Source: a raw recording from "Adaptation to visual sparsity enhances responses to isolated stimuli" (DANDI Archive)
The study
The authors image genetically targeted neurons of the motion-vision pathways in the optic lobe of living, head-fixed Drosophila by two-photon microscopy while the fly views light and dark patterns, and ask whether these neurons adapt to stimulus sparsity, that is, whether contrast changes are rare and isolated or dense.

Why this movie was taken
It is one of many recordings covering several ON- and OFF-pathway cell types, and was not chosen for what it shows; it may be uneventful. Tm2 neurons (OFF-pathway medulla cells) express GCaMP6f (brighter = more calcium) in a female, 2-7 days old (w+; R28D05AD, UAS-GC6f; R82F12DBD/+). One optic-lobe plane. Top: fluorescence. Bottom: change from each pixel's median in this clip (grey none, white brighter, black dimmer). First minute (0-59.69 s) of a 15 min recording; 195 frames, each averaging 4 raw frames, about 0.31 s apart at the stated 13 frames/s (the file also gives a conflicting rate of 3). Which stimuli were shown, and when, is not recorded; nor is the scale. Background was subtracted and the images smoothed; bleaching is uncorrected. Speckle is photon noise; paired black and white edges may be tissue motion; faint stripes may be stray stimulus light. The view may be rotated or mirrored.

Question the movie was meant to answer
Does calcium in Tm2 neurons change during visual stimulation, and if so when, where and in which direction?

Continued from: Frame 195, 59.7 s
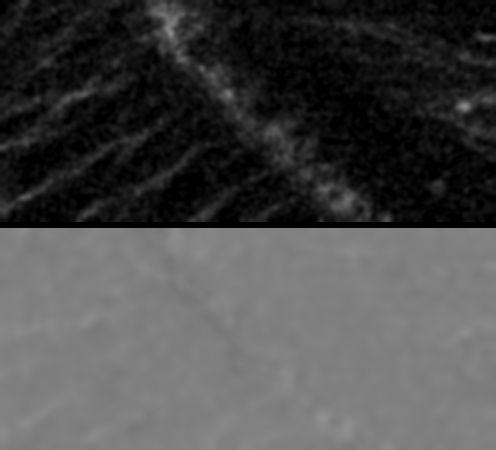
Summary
Tm2 neurons relay darkening from L2 toward T5. In earlier work, dimming relieves L2 of histamine inhibition; L2 then excites Tm2, and calcium enters its arbors. Here Tm2 columns form a beaded synaptic band joined by axons; neurites on both sides favour a deep medulla layer over lobula terminals. After an early elevation at one end that held from about 0.3 to 4 s, calcium stayed low between nine brief surges. Each travelled column to column in about 0.3 to 0.6 s, entered axons too, and mostly cleared within one to two seconds without a plateau. Reversed responses began near 7.7, 19.7, 32.0, 44.0 and 56.3 s; forward ones near 12.6, 24.6, 37.2 and 49.2 s. Each direction recurred about every 12 s at 13 frames/s, the rate that fits a 15 min recording. Probably dark edges crossed the receptive fields in alternating directions. The cells ended at rest.

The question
Yes for the calcium, only indirectly for the stimulus. Tm2 calcium clearly changes, and the clear changes are increases of about two to five times the resting signal at the peak: the arbors rise first at one end in forward sweeps and at the other in reversed ones, and are back near rest by 59.7 s. The peak moves along recognisable arbors in all nine, which motion or focus cannot easily produce. No convincing decrease below rest appeared, although bright bars lower Tm2 calcium in other work (PMC8371135); dark lines, as at 0.0 and 18.2 s, fit displacement. A second Tm2 fly, also recorded from the start, shows the early elevation and nine alternating sweeps within about half a second of the same times, which strongly supports visual drive. With no stimulus record, the link to darkening specifically, or to sparsity adaptation, cannot be shown.

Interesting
1. Small groups of columns between the middle and the far end brightened outside the alternation, most convincingly in arbors and axons together at 51.7-52.3 s, and in arbors at 47.1 s and more weakly at 34.5 s, each about 3 s after a sweep. This could reflect local dimmings, surround input or spontaneous activity; the tissue was in place each time. Confidence that calcium rose is moderate, for the cause low. Averaging many cycles against the stimulus log, then blank-screen controls, would test it.

2. The arbors that lead forward sweeps reached similarly high calcium at 37.2 and 49.2 s, and in the reversed sweeps from 20.0 to 56.6 s, suggesting little loss of response over 12 s. Confidence is low to moderate, since peaks are brief, sampled coarsely and clipped in display. Measuring raw peaks over the full 15 minutes while varying the interval would test it.

3. Calcium did not always clear in recruitment order: one leading group lingered after the sixth and eighth sweeps, and the axons after the eighth. Higher peaks, local differences in buffering and extrusion, or extra input could explain this. Confidence is moderate for the leading group, low for the axons. Faster, motion-corrected imaging with uniform flashes, comparing decays at matched peaks, would separate these.

